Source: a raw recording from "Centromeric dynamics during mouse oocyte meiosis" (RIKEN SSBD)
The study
Confocal time-lapses of mouse oocytes in meiosis, on SUMO, PIAS ligases, Sgo2 and PP2A at centromeres, and on centromeric cohesion.

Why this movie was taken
It is one of several recordings of tagged SUMO proteins and the SUMO-conjugating enzyme UBC9; the file name suggests Fig. S1C. Going by the folder name, this oocyte expresses SUMO2 in its conjugatable (gg) form; the set also includes a non-conjugatable (ga) form of SUMO3. Green is tagged SUMO2. Magenta is not named for this set and is probably H2B-mCherry (chromosomes). No drug treatment is stated. It is one of two recordings in its session, probably consecutive parts; the stage at the first frame is not recorded. Each of the 15 frames is a maximum projection of 10 planes 2.7 µm apart, so depth is lost and overlapping objects merge. Frames are about 9.41 min apart, from 0 to 131.7 min; 0.085 µm per pixel, field 30 µm. Images are smoothed, gamma 0.8, with one fixed contrast per channel; bleaching is uncorrected, and a weak channel can show mostly background. Whole-field jumps are probably the microscope re-centring.
Question the movie was meant to answer (inferred): where is conjugatable SUMO2 in the oocyte relative to the chromosomes, and does its distribution change over time?

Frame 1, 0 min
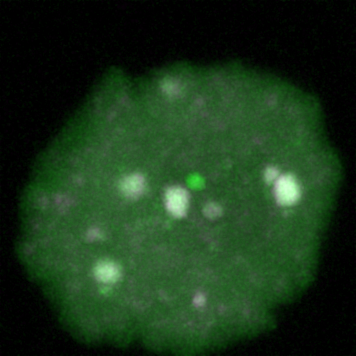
This is the nucleus (germinal vesicle) of a mouse oocyte, most likely still in prophase I arrest. The SUMO2-rich body is about 27 µm across, which fits a germinal vesicle and is far too small for a full-grown oocyte of roughly 75-80 µm. The dark surround is then cytoplasm, and the sharp boundary suggests that the nuclear envelope still holds SUMO2 inside.

SUMO2 is a small protein that UBC9, often helped by ligases such as PIAS, attaches to lysines on target proteins and that SENP proteases remove. Its C-terminal di-glycine makes this attachment possible, so tagged SUMO2 can report conjugates, although the free pool glows too. When the oocyte resumes meiosis, the envelope breaks down, chromosomes condense and a spindle forms; the experiment asks where SUMO2 goes relative to chromatin.

For now, SUMO2 fills the nucleoplasm and concentrates on several compact foci that also carry the probable H2B signal. These are probably chromocentres, clusters of pericentromeric heterochromatin, where SUMO is also found by staining in other mouse oocytes [PMC9194678]. The remaining chromatin is faint and dispersed rather than condensed into bivalents, and no H2B ring surrounds a nucleolus. One round SUMO2 body, about 1.5 µm wide, lacks obvious H2B and lies beside a chromocentre. Its identity is unknown; a true PML body is unlikely, because mouse oocytes are reported to lack them [PMC9194678]. The lobed nuclear outline alone cannot show that breakdown is near.

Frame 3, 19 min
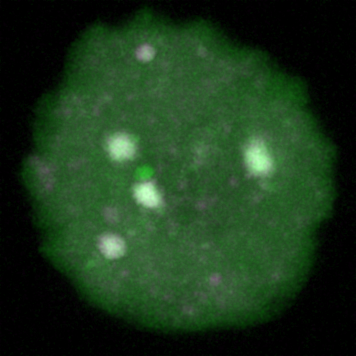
The oocyte is still holding its germinal vesicle intact: SUMO2 stays inside a sharp nuclear boundary, and the chromatin has not condensed into bivalents. The envelope is flexible, however. Its notches and bulges appear at different places at 0, 9 and 19 min, so the earlier lobing looks like reversible fluctuation rather than the start of breakdown. In other mouse-oocyte studies, cytoskeleton-driven forces in the cytoplasm agitate the envelope and stir the nuclear contents; that is probably the cause here too, but neither actin nor microtubules are labelled.

The four main SUMO2-rich chromocentres persist but shift relative to one another by up to about 3 µm, more than an in-plane turn of the nucleus explains. Tilting in depth or independent chromatin movement could both contribute. The H2B-poor SUMO2 body changes sides around its neighbouring chromocentre, overlapping it at 9 min in projection and separating again by 19 min, so it remains a distinct body. SUMO2 shows no clear redistribution between chromatin and nucleoplasm.

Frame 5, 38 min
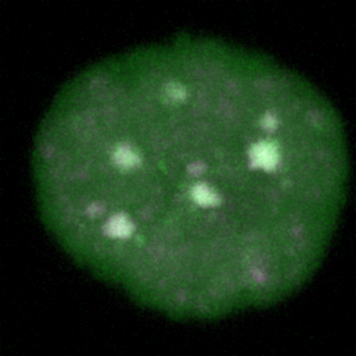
The oocyte keeps its germinal vesicle through 38 min: SUMO2 remains sharply confined to the nucleus, and the chromatin shows no bivalents. The nuclear outline has become smoother, so the earlier fine notches were not heading toward breakdown.

Chromatin moved most between 19 and 28 min. If the foci are matched correctly, the inner chromocentre moved about 3-4 µm away from its former neighbour and toward the chromocentre on the opposite side. Other spacings shortened mainly along one direction, so nuclear tilt probably contributes. A smaller SUMO2- and H2B-positive focus now stands beside that opposite chromocentre. A similar companion was already there at 0 min and then merged with it in projection, so tilt has probably uncovered it again rather than a fused cluster having split.

The round, H2B-poor SUMO2 body is no longer visible. By 28 min only a faint streak lies between chromocentres, and a small one persists at 38 min. The body may have dispersed or lost SUMO2, but at 1.5 µm it could also lie between the 2.7 µm-spaced planes or outside the stack. Chromocentres keep their SUMO2 in proportion to H2B, which argues against a general loss of SUMO2 from the nucleus.

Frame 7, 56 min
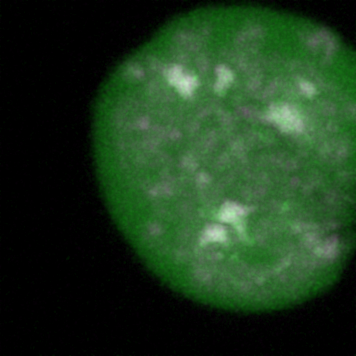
The oocyte still has an intact germinal vesicle, because SUMO2 remains sharply nuclear, but its chromatin changes abruptly between 47 and 56 min. At 47 min the chromocentres are mostly compact and only modestly rearranged. By 56 min several are elongated or angular, and short SUMO2-positive strands extend near the lower pair. If these foci are matched correctly, that pair closed from about 9 to 2 µm; nuclear tilt could account for part of this.

The brightest chromocentres lose over a quarter of their SUMO2 contrast against the nucleoplasm, which is about 20% brighter, especially in an H2B-poor peripheral zone. Their H2B contrast falls by about the same fraction, so the simplest reading is that heterochromatin is being stretched out and the rest of the chromatin is becoming denser, not that SUMO2 is being selectively stripped. A different depth of the nucleus within the stack could contribute, and free and conjugated SUMO2 cannot be told apart. The H2B-poor rim suggests that chromatin is drawing away from the envelope.

Together with the smoother, rounder outline, these changes fit early chromatin remodelling before envelope breakdown, when rising CDK1 activity promotes condensation in other oocytes. No individual bivalents are resolved, so meiotic resumption remains a possibility.

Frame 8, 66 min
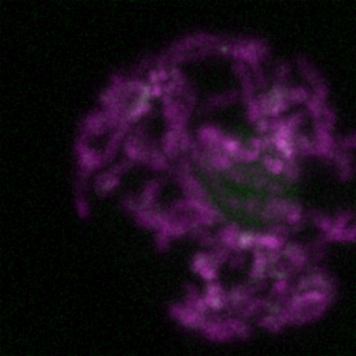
The oocyte has resumed meiosis: its germinal vesicle broke down between 56 and 66 min. SUMO2 no longer fills a bounded nucleus and has fallen almost to background, while total H2B signal is unchanged, so focus loss or bleaching is an unlikely cause. Most nuclear SUMO2 probably escaped through the opened envelope; spreading from a 27 µm nucleus through a 75-80 µm oocyte would dilute it more than 20-fold.

Chromocentres also lost most of their SUMO2. Conjugates there may have been removed by SENPs, or their carrier proteins may have left the chromatin. Part of the bound pool may never have been conjugated: in another oocyte of this set, non-conjugatable SUMO3 is also enriched at chromocentres, more weakly, and falls at breakdown. Weak SUMO2 still marks most of the chromatin, with brighter patches. It also fills a round, H2B-poor body about 9 µm across with a fairly sharp edge, probably the nucleolus, which stood out as SUMO2 drained from the nucleoplasm around it.

Chromatin has become thick strands separated by clear gaps, still spread over roughly the old nuclear area and indented on one side. This indicates rapid condensation, although individual bivalents remain unresolved. The remodelling at 56 min now looks like a prelude to breakdown.

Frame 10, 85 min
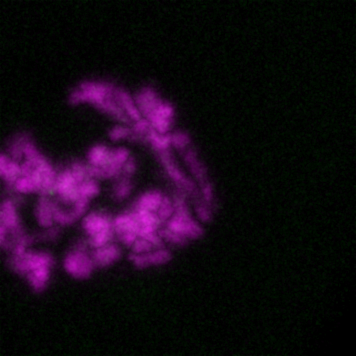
The oocyte is packing its chromatin into separate meiotic chromosomes and drawing them together. The H2B-positive mass narrows from at least 24-26 µm at 66 min to about 20 µm at 75 min, when it is still a network of long strands. By 85 min it has become brighter, blocky bodies 2-3 µm wide, probably bivalents or small groups of them, although some paired threads remain along one side. This fits condensin-driven compaction under high CDK1 activity. In other mouse oocytes, cytoskeletal forces also gather chromosomes after breakdown, but no spindle is labelled here, and one edge of the mass now lies outside the field.

SUMO2 keeps falling. The round H2B-poor body is gone by 75 min, which fits dissolution of the nucleolus after breakdown; a broad SUMO2-rich patch over one chromatin mass at 75 min may be its remnant, and is not evident by 85 min. SUMO2 on chromatin as a whole fades more gradually, from roughly 8% of the earlier nucleoplasmic level at 75 min to about 6% at 85 min. At 85 min one tiny SUMO2 spot lies between chromosomes, too isolated to call a centromere. H2B brightens meanwhile, so SUMO2 is not simply out of focus.

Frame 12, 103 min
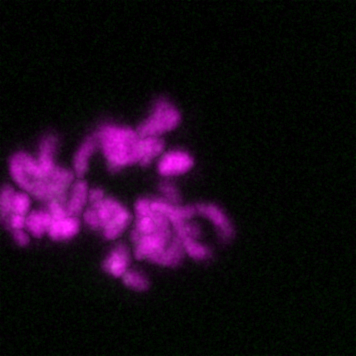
The oocyte is individualising its chromosomes, about 40 min after envelope breakdown. By 94 min a straight rod and a compact body stand out at the edge of the mass; by 103 min that body is a bright oval about 3 by 2 µm. The long paired threads have given way to a shorter pair of arms at the same edge, probably the same chromosome; by 103 min they form an open loop that could be a bivalent held by crossovers. Other chromatin remains clumped. Brighter H2B and cleaner gaps fit continued condensin-driven shortening, although projection can make a tilted rod look short and bright.

Gathering has slowed: the mass still spans nearly 20 µm, with one edge at the field limit. Chromosomes flank an H2B-free gap. In other mouse oocytes, chromosomes spread around a microtubule ball early in prometaphase, which could be starting here, but microtubules are unlabelled.

The tiny SUMO2 spot is absent at 94 and 103 min, so it was not a lasting centromeric focus. A weak SUMO2 signal nevertheless still coats the chromosomes, about 7-10% of the earlier nucleoplasmic level and well above the cytoplasm. It is not simple bleed-through, since it varies between chromosomes independently of H2B and is almost absent at this stage in the oocyte with non-conjugatable SUMO3. At 103 min one small outlying chromosome body carries about twice the average SUMO2 for its H2B.

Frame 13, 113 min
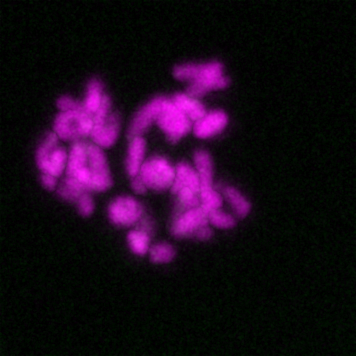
The oocyte is still shortening and separating its bivalents, now about 50 min after envelope breakdown, and is drawing them into a rounder group. The whole H2B-positive mass is back in the field after a shift of the view. It measures about 18 by 17 µm; its long axis has shortened while the other has widened slightly, so chromosomes are rearranging more than simply packing inward.

Two round bodies about 2.5-3 µm wide now stand where one composite clump was, perhaps neighbouring bivalents that separated or a chromosome arriving from the side cluster. That cluster has parted from a straight rod by about 1 µm. Within it, two bodies show H2B-poor centres, as ring bivalents held by crossovers would, although overlapping arms could look similar.

One round body now lies within the chromosome group, and the H2B-free gap has not grown, so the microtubule-ball idea gains no support. Weak SUMO2 still covers the chromosomes, including those previously cut off by the field edge, with no sharp dot on each as a general centromere label would give. The small outlying body keeps a brighter SUMO2 patch, more than twice the average for its H2B, which could be pericentromeric, though no marker shows this.

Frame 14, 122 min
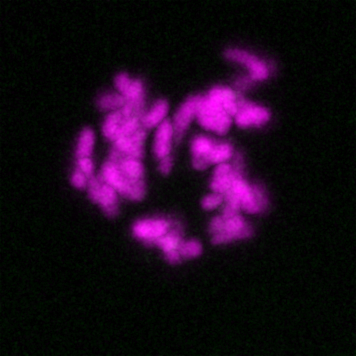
The oocyte is clearing chromosomes from the middle of the group, leaving a broken ring around an H2B-free space about 5 µm across at its widest; the largest clear circle within it has grown from about 2 to 3.5-4 µm. After allowing for the whole group's shift, the round body that lay inside at 113 min has probably moved about 2 µm outward to join the chromosomes beside it, and the nearest body on the opposite side has moved outward by about as much. The group stays roughly 17-19 µm across, so this is rearrangement rather than expansion.

This revives the microtubule-ball idea: in other mouse oocytes, chromosomes are pushed to its surface and then form a belt around the young spindle. An empty centre in projection fits a belt seen end-on better than a complete shell, but a turn of the group could also open the gap, and microtubules are unlabelled.

Bivalents also turn individually: an outer ring-like body now looks like a narrow rod, and both round bodies look elongated or two-lobed. SUMO2 on the chromosomes is fading but still above the cytoplasm, and the enriched patch stays on the same outlying body.

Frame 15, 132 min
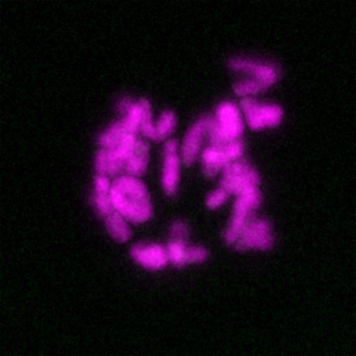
The oocyte keeps its chromosomes in a broken ring about 70 min after envelope breakdown, while individual bivalents keep turning. The H2B-free centre persists and is still nearly 5 µm across at its widest, but a rod and short arms now project into it, so the largest clear space has shrunk from 3.5-4 to about 3 µm. A young spindle could lie there, but this frame adds little support; microtubules are unlabelled and no metaphase plate has formed.

One side of the group slid about 1.5 µm past the other, without the matching sideways shifts of a simple in-plane turn. Chromosomes are probably still being moved semi-independently, although tilt may contribute. The outer rod now seems to lie against its neighbouring cluster. Beside it, a two-lobed mass has become an oval with an H2B-poor centre, as a bivalent with two crossovers would look face-on, although overlapping bivalents could mimic this. An outlying chromosome, already bent at 122 min, now shows both arms clearly in an open V.

SUMO2 lost its strong nuclear and chromocentre enrichment at breakdown and has not regained it. A weak chromosomal signal remains, about 6-7% of the former nucleoplasmic level and still falling, with one patch about 2.5 times the average for its H2B on the same outlying body as before. Conjugated SUMO2 probably persists there, but no centromere marker places it.

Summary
The oocyte resumes meiosis during this movie. From 0 to 47 min it keeps its germinal vesicle: SUMO2 stays inside the envelope, fills the nucleoplasm and concentrates on H2B-positive foci, probably chromocentres. The nuclear outline fluctuates, then smooths, and the foci shift, but chromatin remains dispersed. At 56 min the foci become angular and strand-like and lose SUMO2 and H2B contrast together, probably early remodelling.

The envelope gives way between 56 and 66 min. Nuclear SUMO2 falls almost to background, probably by escape and dilution into the large cytoplasm, while the chromatin becomes thick strands. A round SUMO2-filled body about 9 µm across, probably the nucleolus, is left at 66 min and gone by 75 min. In other oocytes rising CDK1 activity drives both breakdown and condensation. From 75 to 113 min the strands gather and shorten into separate bodies, probably bivalents. By 122 min they form a broken ring around an H2B-free centre up to about 5 µm across, which persists but partly fills in at 132 min. A young spindle may occupy it, although microtubules are unlabelled. No metaphase plate or chromosome segregation is seen.

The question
The movie answers this partly. Before breakdown SUMO2 is nuclear and enriched at probable chromocentres, and at first also in one H2B-poor body. The distribution changes sharply between 56 and 66 min, when the nucleoplasmic and chromocentre signals collapse. It does not vanish: weak SUMO2 stays on the chromosomes to the end, about 6-7% of the former nucleoplasmic level at 132 min, with one richer patch on the same outlying body from 103 to 132 min. Two other SUMO2 oocytes in the set also keep weak chromosomal signal an hour or so after breakdown, whereas one with non-conjugatable SUMO3 has almost none, so the residue probably depends on conjugation.

The movie cannot say whether this residue is centromeric, because no centromere is marked and the fixed contrast suits the bright nucleus. It also cannot separate free from conjugated SUMO2 before breakdown: non-conjugatable SUMO3 is enriched at chromocentres too, though more weakly. That comparison is one oocyte and a different paralogue.

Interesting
1. A round SUMO2 body about 1.5 µm wide lies beside a chromocentre until 19 min and is gone by 28 min, well before breakdown. Its existence is clear, but its dispersal is uncertain because it may have left the sampled planes; similar bodies in other SUMO2 oocytes of the set last until breakdown. PML bodies are reported absent from mouse oocytes, where stress can send SUMO to large SC35-positive speckle compartments [PMC9194678], so SC35 staining with finer z-sampling would be a good first test.

2. Chromocentres lose most of their SUMO2 at breakdown, while H2B persists. SENPs may strip the conjugates, SUMOylated carriers may leave, or non-covalently bound SUMO2 may be released. The loss is well supported; the dip at 56 min is shared with H2B and is not evidence that it started earlier. SENP inhibition, a non-conjugatable SUMO2 and faster imaging with an envelope marker would help.

3. Chromocentres are scattered at 0 min, with no H2B ring around a nucleolus, although this oocyte resumes meiosis. Three other oocytes imaged the same way show an obvious ring, so projection alone does not hide it. This oocyte probably has the non-surrounded chromatin type, whose embryos are reported to stop at the two-cell stage [PMC10380668]. Confidence is moderate; DNA and nucleolar staining with finer sections would test it.

